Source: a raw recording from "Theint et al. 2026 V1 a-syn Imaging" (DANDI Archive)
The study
Lewy body dementias involve alpha-synuclein aggregates in cortical neurons and impaired visual perception. Thy1-jRGECO1a mice received an injection into primary visual cortex (V1) of either alpha-synuclein pre-formed fibrils, which seed aggregates, or a control solution, and were imaged awake through a cranial window over the following months.

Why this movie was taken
It is one of many recordings of spontaneous or visually evoked activity. It shows upper-layer V1 of awake, head-fixed mouse 594, 4 months after injection; which injection is not stated. jRGECO1a brightens in neurons and their processes when they fire; it does not report aggregates. Left: fluorescence, fixed contrast. Right: same field, rise above each pixel's 30th percentile in this clip (black 0%, white +60%); faint flickering grain is photon noise. By protocol, gratings drifting in one of 8 directions were shown to the opposite eye for 1 s, with 3 s of gray between; onset times and directions are unknown. The clip is a 59.6 s excerpt, 150 frames, each averaging four raw frames (0.4 s per frame), 1.1 µm per pixel, smoothed and rigidly aligned; motion in depth and bleaching are uncorrected.

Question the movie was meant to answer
Which neurons or processes change in brightness during grating presentation, when, and how strongly?

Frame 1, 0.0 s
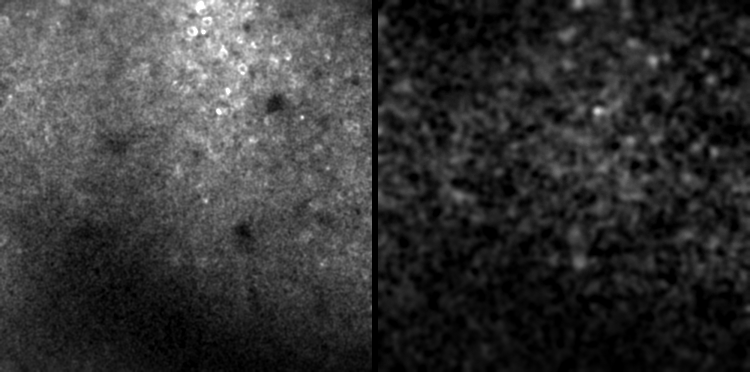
Upper-layer V1 contains excitatory neurons embedded in neuropil, a mesh of dendrites and axons too fine to resolve here. A cluster of small cell bodies shows as rings, because jRGECO1a fills the cytoplasm and is largely excluded from the nucleus. The diffuse signal around them is mostly neuropil, and the compact dark gaps are probably blood vessels passing through the plane. The broad dim region may lie under a surface vessel or poorer window, so weak signal there need not mean silent neurons.

When a neuron spikes, calcium enters through voltage-gated channels and binds the sensor, which brightens quickly and then fades; after gratings, V1 cells of Thy1-jRGECO1a mice lose half their signal in only 0.1–0.2 s (PMC6181368). In healthy mouse V1, many neurons prefer particular grating directions, so each stimulus should recruit a different, sparse subset, with neuropil reporting pooled local and incoming activity. The experiment asks whether seeded alpha-synuclein alters that recruitment; this mouse's injection is unstated.

At this moment firing is sparse but the network is not silent: neuropil sits diffusely about 8% above its own baseline. One cell body at the edge of the cluster stands clearly above that, at about 30%, so it has probably fired recently, while a few fainter spots are close to noise. Without stimulus timing, this activity could be evoked or spontaneous.

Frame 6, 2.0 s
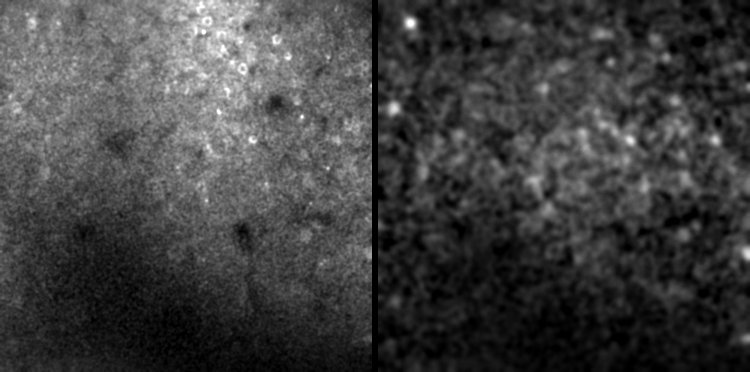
The network moves from sparse firing to broader activity. The cell that was active at the start fades gradually, from about 30% to 14% above baseline by 1.2 s. That is slower than the sensor's own decay, so it probably kept firing at a falling rate. A neuron at the far upper-left margin then peaks at 0.8 s and fades, and at 1.2 s the neuropil is at its quietest.

From 1.6 s, a cell body just below the cluster brightens and stays elevated at 2.0 s, while another on the cluster's right flank peaks at 1.6 s and is already declining. By 2.0 s two further spots on the left, probably cell bodies, stand out, and neuropil rises across the middle of the field. That pattern suggests shared input depolarising many fine processes while only a few neurons fire strongly. A grating could cause this, but so could arousal or locomotion. Some cluster cells also lose their rings between 0 and 2 s, so a small depth shift may contribute to the diffuse rise.

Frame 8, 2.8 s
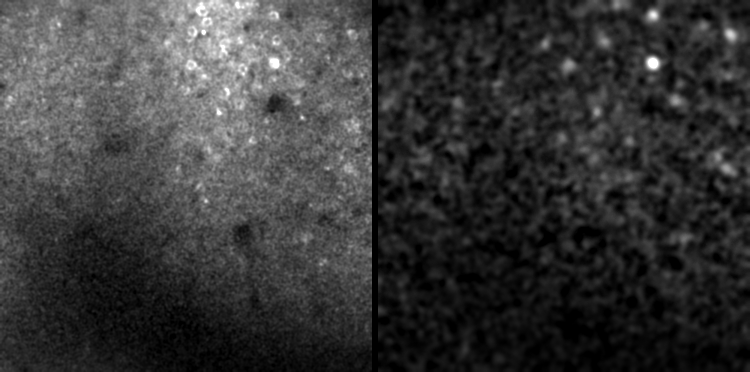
The network shifts from a broad rise toward sparse, strong firing. Neuropil activity across the field declines from about 13% above baseline at 2.0 s to 9% at 2.8 s, so the shared input is waning but not gone. The two left-hand spots and the cell below the cluster also fade, consistent with calcium clearance after a short burst.

As that activity subsides, a neuron on the cluster's right side, just above the dark vessel-like gap, switches on by 2.4 s and is slightly stronger at 2.8 s, about 67% above baseline over the whole cell body. With a sensor that loses half its signal in 0.1–0.2 s, holding that level for 0.4 s requires continued spiking. By 2.8 s two more cells respond strongly, one near the top edge and one toward the upper right, with weaker rises nearby.

This staggered, selective recruitment could reflect orientation tuning, but spontaneous firing would look similar. The cluster rings keep their contrast through this interval, so a depth shift is unlikely to explain the strongest cell's sustained rise.

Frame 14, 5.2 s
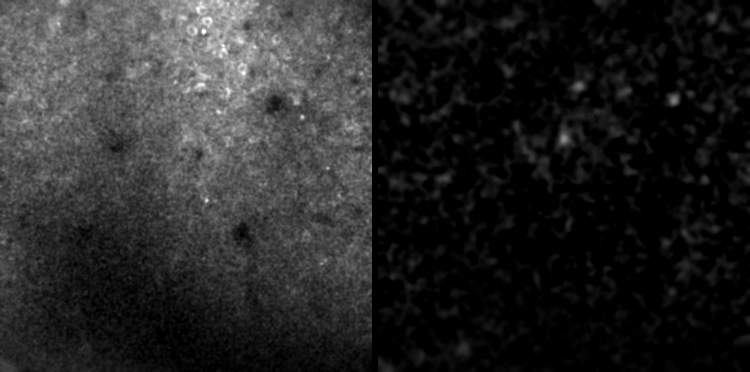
The network keeps handing activity from one small group of neurons to another, then falls quiet. The strong cell above the vessel-like gap weakens at 3.2 s and has lost most of its signal by 3.6 s, so its firing probably dropped soon after 2.8 s. A neuron beside that gap rises at 3.2 s and peaks at 3.6 s, together with one below the cluster and another in the upper left; all three are weaker by 4.0 s. Two neighbours above the lower gap then brighten at 4.4 s and fade by 4.8 s.

Strong onsets from 2.4 to 4.4 s span more than one 1 s grating, so some were probably spontaneous or followed stimulus offset. Neuropil surges field-wide at 3.2 s, to about 13% above baseline, matching its 2.0 s peak and reaching the dim region more strongly; it rises again at 4.4–4.8 s, mostly around the lower cluster. Two surges 1.2 s apart cannot both be grating onsets.

By 5.2 s only faint spots remain and neuropil has dropped about 9 percentage points in 0.4 s. The sensor is fast enough to follow that, and most cluster rings stay visible with only slightly less contrast, so synchronous loss of input explains the drop better than brain movement.

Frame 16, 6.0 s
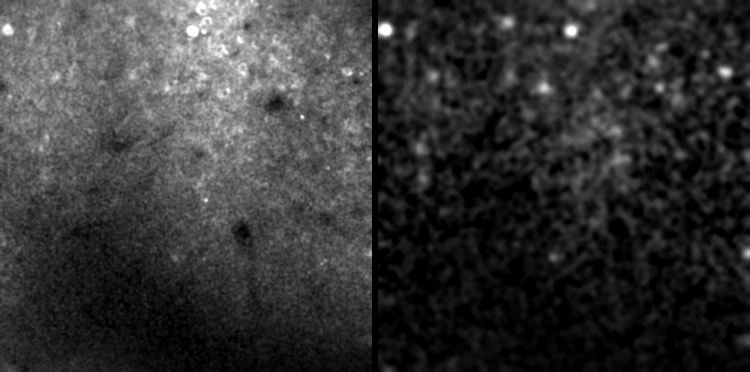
The network swings from its quietest point so far to abrupt, synchronous recruitment. At 5.6 s almost nothing rises above baseline, although the cluster rings remain visible, so low firing is a better explanation for the lull than loss of focus. By 6.0 s a cell on the cluster's left side and another at the far upper-left margin reach the display limit. Weaker responses appear toward the upper right, at the right margin and below the cluster.

Such steep rises within 0.4 s probably reflect bursts of spikes. The cluster cell changes from ring to filled disc while neighbouring rings persist, which favours calcium entry in that cell; saturation and out-of-plane cytoplasm may hide its dark nucleus.

Neuropil also climbs by about 11 percentage points, especially in the middle of the field, consistent with shared visual or arousal-related input. The rings hold steady contrast across this change, so a depth shift is not needed to explain it, though a small one cannot be excluded.

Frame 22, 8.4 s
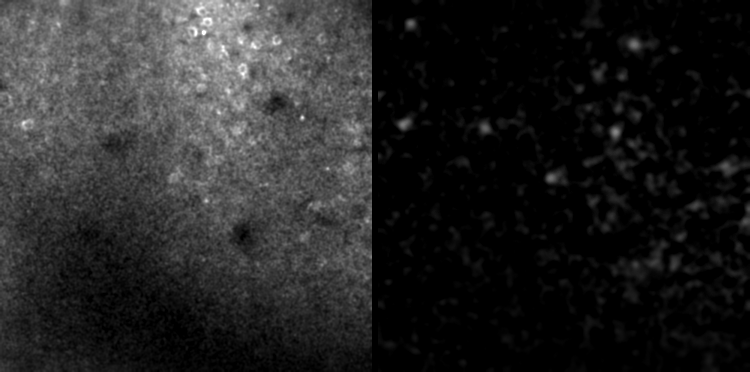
The network breaks its synchronous burst into a relay of brief, separate responses, then quiets again. The cluster cell regains its ring by 6.4 s as calcium clears, while a neuron toward the upper right holds its signal from 6.0 to 6.8 s, probably through repeated spiking. The neuron beside the upper vessel-like gap that peaked at 3.6 s builds again from 6.8 s and nears the display limit at 7.6 s; the cell below the cluster, also active at 3.6 s, fires again at 7.2 s. Both are near baseline by 8.0 s, which fits a sensor that loses half its signal in 0.1–0.2 s (PMC6181368) and needs no movement.

Two cells repeating together after 3.6–4.0 s match the stimulus cycle. Mid-field neuropil peaks at 6.4 s, about 4 s after its rise at 2.0 s, then subsides. That is suggestive, but other rises fall between, and a single repeat cannot establish visual locking.

At 8.4 s only weak spots remain. Sharp cluster rings argue against simple defocus, so firing is probably low.

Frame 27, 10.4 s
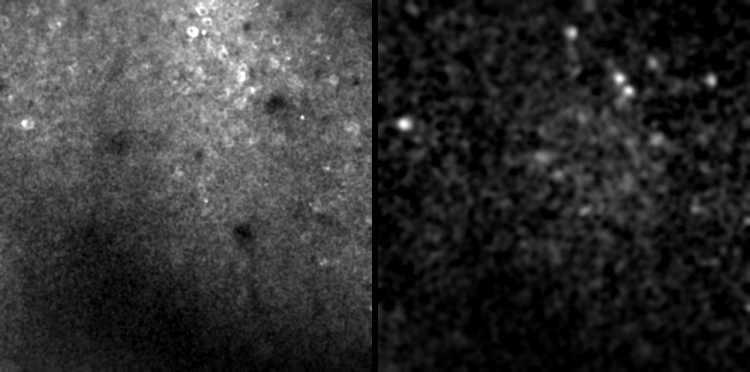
The network sinks into its deepest lull so far, then recovers in its largest single upswing. Neuropil falls steadily from 8.4 s to about 11% below baseline at 9.6 s while the cluster rings stay sharp, so low firing is more likely than lost focus. Mid-field neuropil begins to rise at 10.0 s with one cell below the cluster. At 10.4 s a cell near the left margin, an adjacent pair on the cluster's lower right, a cell on its left side and one toward the upper right brighten strongly, probably through bursts of spikes.

Neuropil climbs some 17 percentage points in 0.8 s, yet only to about 6% above baseline, half its level at 2.0 or 3.2 s. The swing is large because it starts from near silence.

Lulls at 1.2, 5.6 and 9.6 s, each followed by a neuropil rise, repeat about every 4 s, which is what gratings could produce. Only the left-side cluster cell seems to repeat from 6.0 s, so another grating direction may be recruiting a partly different set. The rise also reaches the dim region, however, so arousal, slight brain movement or stray screen light could contribute to its diffuse part.

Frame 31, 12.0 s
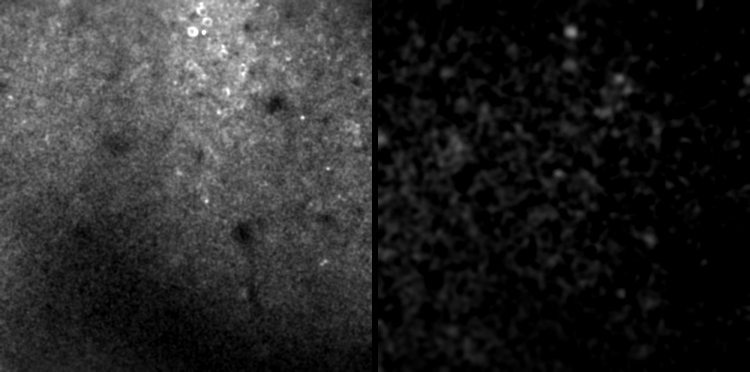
The network carries its activation forward in a few neighbouring neurons, then quiets abruptly. The lower-right cluster pair dims by 10.8 s as an adjacent cell rises, peaking at 11.2 s and weakening by 11.6 s; these cells may share input but respond with different latencies. The left-side cluster cell dips at 10.8 s, recovers at 11.2–11.6 s and is still raised at 12.0 s, which suggests renewed spiking rather than slow calcium clearance alone. By contrast, the left-margin cell goes from near the display limit to near baseline in 0.4 s, as expected when spiking stops, because the sensor's half-decay is only 0.1–0.2 s.

Neuropil builds to about 9% above baseline at 11.2–11.6 s, long enough to fit a 1 s grating plus decay. It falls back to baseline at 12.0 s, with the left keeping a weak signal. The cluster rings and vessel-like gaps keep their contrast, so this looks like a shared loss of input rather than a depth shift. It precedes the next lull expected from a 4 s rhythm, near 13.6 s, so it neither confirms nor refutes that rhythm.

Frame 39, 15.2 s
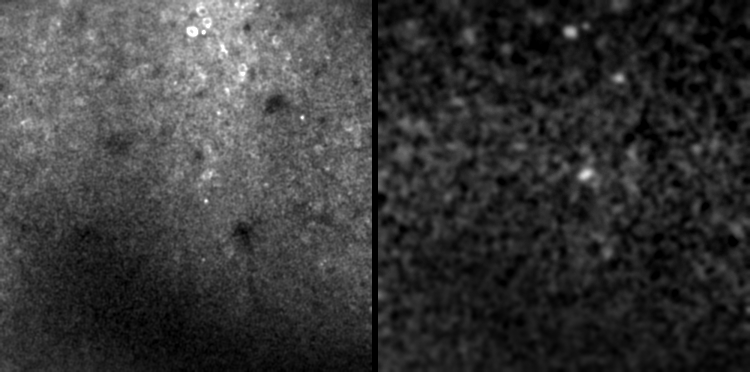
The network falls silent, then enters another broad activation in which neighbouring neurons fire in turn. Almost nothing exceeds baseline from 12.4 to 13.2 s, although the cluster rings stay sharp, so firing is low. Neuropil rises abruptly at 13.6 s, close to the time expected from the 4 s rhythm, which strengthens the case for visual drive.

An adjacent pair on the cluster's lower right is clearest at 14.0 s; one cell drops out by 14.8 s while the other remains active. A left-margin cell, probably the one seen at 10.4 s, flares at 14.8 s and has lost most of its signal by 15.2 s, consistent with a short burst and a fast sensor. At 15.2 s the left-side cluster cell brightens, as does one below the cluster beside a cell active at 14.0 s.

The left-side cell's late response suggests loose stimulus locking at best. Neuropil grows to its highest in this interval at 15.2 s and reaches the dim region, more than 1 s after the abrupt onset, so arousal or further input probably adds to any response at 13.6 s.

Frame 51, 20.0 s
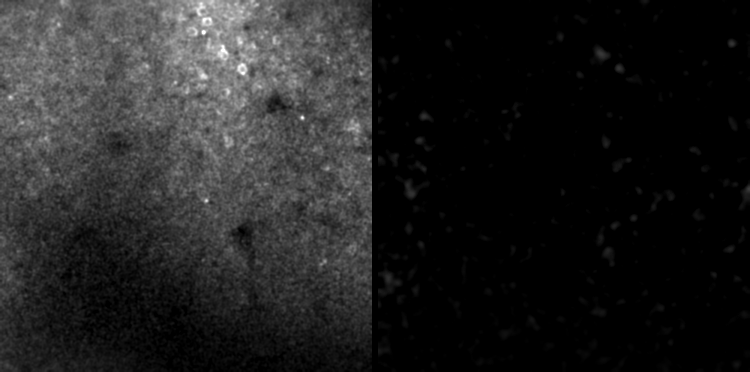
The network stays in a long, diffusely active state while firing passes through several small groups of neurons, then quiets suddenly. The left-side cluster cell fades by 16.0 s, as expected from calcium clearance. At 16.8 s a neuron above the upper vessel-like gap nears the display limit, probably the strong cell from 2.8 s; cells on the cluster's lower right and at the left margin also respond. By 17.6 s it is weak, and the strongest response passes to a neuron near the right margin, probably the one active from 6.0 to 6.8 s. An adjacent pair on the lower right and a cell below the cluster brighten at 18.4 s.

Neuropil holds 5–11% above baseline from 15.6 to 19.6 s, with small peaks at 16.4, 17.2 and 18.4 s. No clear lull appears near 17.2 s, where a 4 s rhythm predicts one. Drive lasting about 4 s is too long for a single 1 s grating and fits a raised arousal state better, so the case for visual locking weakens.

Bright cell bodies are gone by 19.2 s, but neuropil remains raised. At 20.0 s it drops about 10 percentage points almost everywhere, including the dim region. The remaining cluster rings keep nearly their usual contrast, so real quieting is likely, though a small depth shift may add to it.

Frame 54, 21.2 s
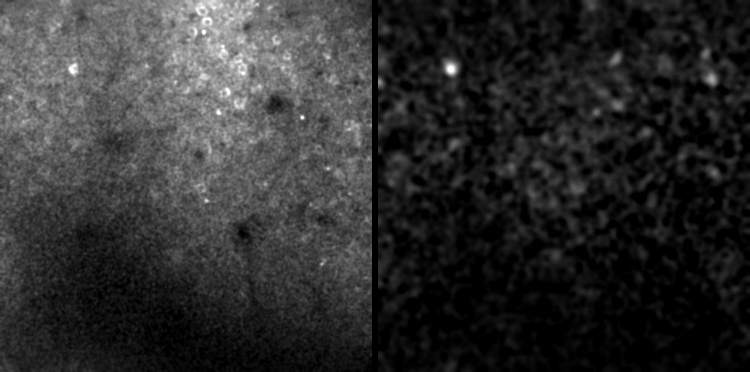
The network stays near silent until 20.4 s, then diffuse signal returns and strong firing appears in one isolated neuron. Neuropil rises abruptly at 20.8 s, mainly on the left and in the middle of the field, with one mid-field spot below the cluster, probably a cell body, that fades by 21.2 s. At 21.2 s an upper-left neuron, indistinct 0.4 s earlier, reaches the display limit, while cells toward the upper right respond more weakly. The upper-left cell's steep onset, without a comparable rise around it, favours a burst of spikes.

The neuropil rise comes roughly 1 s before the 4 s rhythm predicts, further weakening the case for visual locking. It starts on one side and has evened out across the upper field by 21.2 s. The cluster rings show no change of plane large enough to explain it, so input probably returned first to processes on the left, although a slight tilt of the brain could add to the asymmetry.

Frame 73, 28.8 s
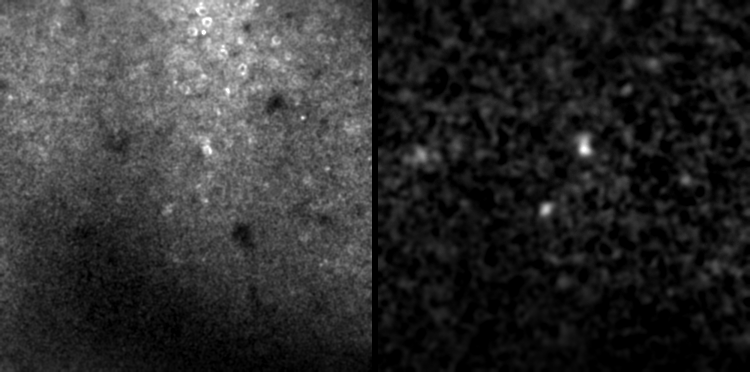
The network cycles between shared drive and sparse firing, each time recruiting a mostly different set of neurons. The upper-left cell is near baseline by 22.4 s, when neuropil is raised on the right. A stronger shared swell follows from 23.2 to 24.0 s, about 10% above baseline. In it the left-side cluster cell, probably the one seen at 6.0 s, fills its ring and reaches the display limit at 23.2–23.6 s as a neuron beside the upper gap fires. The cluster cell fades by 24.4 s and brightens again at 24.8 s, so it bursts twice; two cells on the left respond at 24.8 s. Near silence follows at 25.2–25.6 s.

Neuropil is raised again at 26.4–26.8 s, with cells at the cluster's top edge and around the upper gap, then falls by 27.6 s. The rise at 26.4 s fits the 4 s rhythm, but the swell at 23.2–24.0 s does not, so visual drive stays uncertain. The left-side cell fires at varying phases, so it is probably broadly tuned or driven partly by behavioural state.

At 28.4 s neuropil swells once more as a cell below the cluster reaches the display limit and another farther down brightens. Both are still strong at 28.8 s while neuropil weakens, so these cells joined a shared swell and outlasted it.

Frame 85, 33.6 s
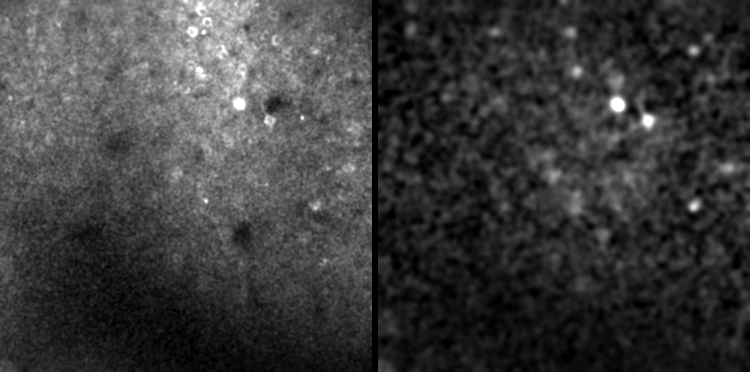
The network flickers through several short, weak swells before much stronger recruitment. Neuropil rises briefly at 29.2 s with a neuron on the cluster's right flank, and the cells below the cluster are near baseline by 29.6 s, as expected after a brief burst. After a dip at 30.0 s, neuropil rises again at 30.4 s with two upper-left cells and two below the upper vessel-like gap, but these have faded by 31.2 s. Little exceeds baseline at 31.6–32.0 s and again at 32.8 s although the cluster rings stay visible, so firing is probably low. A brief swell at 32.4 s separates these lulls, with one cell toward the upper right.

At 33.2 s a neuron immediately left of the upper gap saturates into a filled disc, and by 33.6 s a second just beneath the gap responds strongly while neuropil reaches about 10% above baseline. The bursting cells differ from those at 30.4 s, but one farther down on the right flank responds both times, so a broadly tuned cell or shared input is plausible.

Swells at 29.2, 30.4, 32.4 and 33.2–33.6 s lie only 1–2 s apart, too close for gratings every 4 s to have caused them all. Movement may add to the diffuse signal, but hardly explains the saturated cell.

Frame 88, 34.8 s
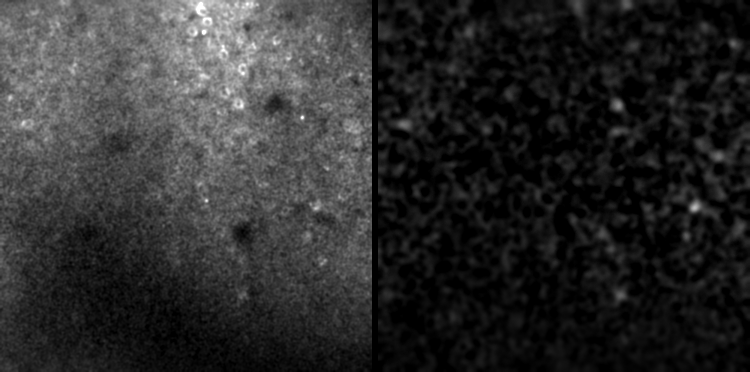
The network's strong recruitment narrows to a few persistently active neurons, then weakens. The neuron beside the upper gap dims slightly at 34.0 s, with a ring starting to show, then fills again at 34.4 s, which suggests a second burst. By 34.8 s its ring is clear and its signal has fallen by more than half, from about 60% to 26% above baseline; the sensor alone can fall that fast once spiking slows.

The neuron beneath the gap is still strong at 34.0 s, at about 63%, drops to 29% at 34.4 s and is gone by 34.8 s. Its cell body blends into the neuropil as it dims, as expected of a cell with a weak resting signal. The right-flank neuron peaks at 34.4 s and outlasts both, consistent with repeated spiking.

Neuropil stays 9–10% above baseline until 34.4 s and falls to about 3% at 34.8 s. Roughly 1 s of raised signal would fit a grating response, though it would fit a brief arousal-related swell equally well.

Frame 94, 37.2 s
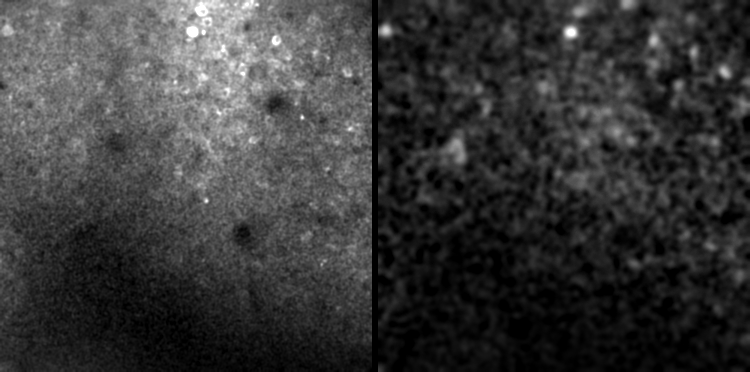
The network rebounds briefly, drops to near silence, then recovers its shared drive, while one neuron fires around both swells. Neuropil rises to about 6% above baseline at 35.2 s and falls again. The left-side cluster cell, probably the one seen at 6.0 s, starts with that rebound and is fullest at 35.6 s, dims at 36.0 s and shows its ring by 36.4 s, then refills at 36.8 s and stays strong at 37.2 s. Clearance followed by a new rise, beside neighbours that keep their rings, points to two separate bursts. The first outlasted a weak swell, so this cell does not need strong shared input to keep firing, though it may need some to start.

Neuropil is lowest at 36.0–36.4 s, especially on the right and in the lower field, then recovers around the cluster at 36.8 s. An upper-right neuron fires strongly then and is weaker by 37.2 s, as a far upper-left margin cell and another on the right respond. This rise comes up to 0.8 s before a strict 4 s rhythm predicts, so visual locking remains uncertain.

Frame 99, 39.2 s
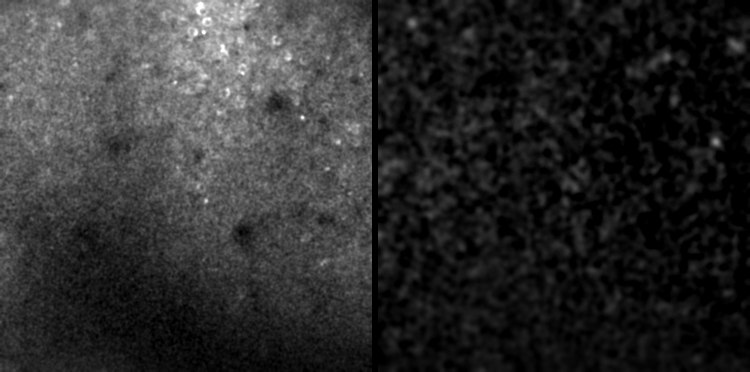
The network lets its shared drive wane slowly and fires only in brief, scattered groups. The left-side cluster cell drops from saturation to a clear ring by 37.6 s, as fast as it did after its 35.6 s burst, so calcium clearance is enough to explain it. An adjacent upper-right pair, a neuron just right of the upper gap and a mid-field cell brighten at 37.6 s, but are weak or gone by 38.0 s.

One probable cell below the cluster, left of that gap, holds a moderate signal at 38.0–38.4 s. A faint oblique streak through it at 38.4 s may be one of its dendrites, though it is close to noise.

Neuropil stays about 6–7% above baseline from 37.6 to 38.8 s and eases to 4% at 39.2 s, when only one weak right-flank spot stands out. No new onset appears at 37.6–38.4 s, but the swell that peaked at 37.2 s is still present then. Its timing is therefore loosely compatible with the 4 s rhythm, while its length, about 2 s, exceeds what one 1 s grating should produce.

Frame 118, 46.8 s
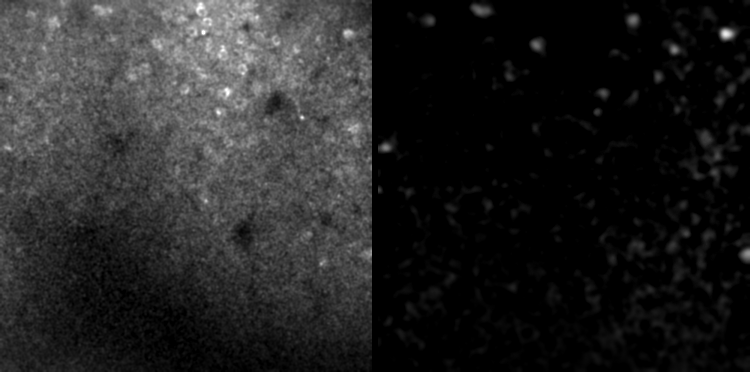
The network alternates short moderate swells with lulls, while firing concentrates in a few neurons, and then the imaged plane shifts. After near silence at 39.6–40.0 s, one cell below the cluster responds at 40.4 s. By 41.6 s neuropil is raised across the upper and middle field, with cells active near the top and toward the upper right. It subsides by 42.8 s and jumps briefly at 43.2 s.

The left-side cluster cell starts to fill with that jump, peaks at 43.6 s as neuropil falls, and refills at 44.4 s just after another lull. Its bursts thus follow or accompany weak swells without scaling with them. A cell left of the upper gap reaches the display limit at 44.4 s and a right-flank cell is strong from 44.4 to 45.2 s, consistent with bursts. All three weaken by 45.6 s.

Between 45.6 and 46.8 s the pattern of rings changes and does not return. Rounded cell bodies appear in the upper left, while original cluster rings fade, so the brain has probably moved in depth. Neuropil drops almost everywhere at the same time, to about 10% below baseline at 46.4 s, so quieting and movement cannot be separated here. Newly visible cells are not proof of spiking, though the brightest, at the upper right, may be firing.

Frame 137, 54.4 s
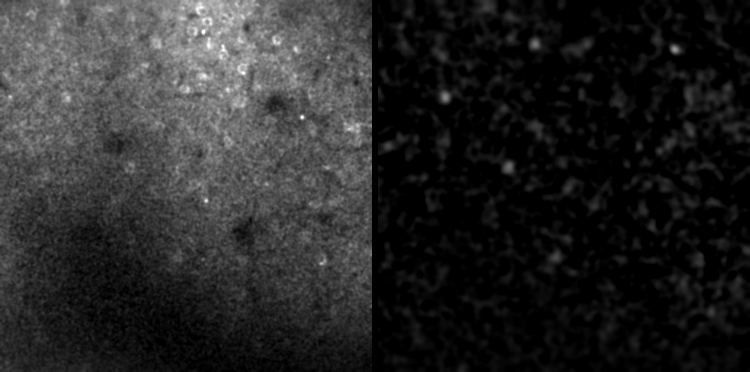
The network's shared drive returns in short swells separated by near silence, now seen in a slightly different plane. Neuropil rises at 47.2–47.6 s, with cells near the top, around the upper vessel-like gap and on the right, two of them reaching or nearing the display limit. By 48.0 s that swell has mostly gone. The upper-right cell from 46.8 s fades more slowly. From 48.4 to 49.6 s almost nothing exceeds baseline while the cluster rings are sharp, so low firing is likely.

At 50.0–50.4 s a cell to the left of the cluster responds, distinct from the repeatedly active one, which stays dark. It had brightened at 47.2–47.6 s and nears the display limit at 54.0 s. Neuropil rises only weakly, in the lower and right field. After another lull at 52.0–52.8 s, neuropil rises again on the right at 53.2 s, then mainly in the upper left at 54.0 s, and is weak across the field at 54.4 s. A second left-hand cell is raised at both 53.2 and 54.4 s, suggesting continued spiking.

A right-margin neuron is raised at 46.8, 48.0, 50.4 and 53.2 s but not in the lulls, so it may share that drive, though edge motion could mimic this. Baselines come mostly from the earlier plane, so the weakness of these swells is uncertain, and their uneven spacing leaves visual locking unproven.

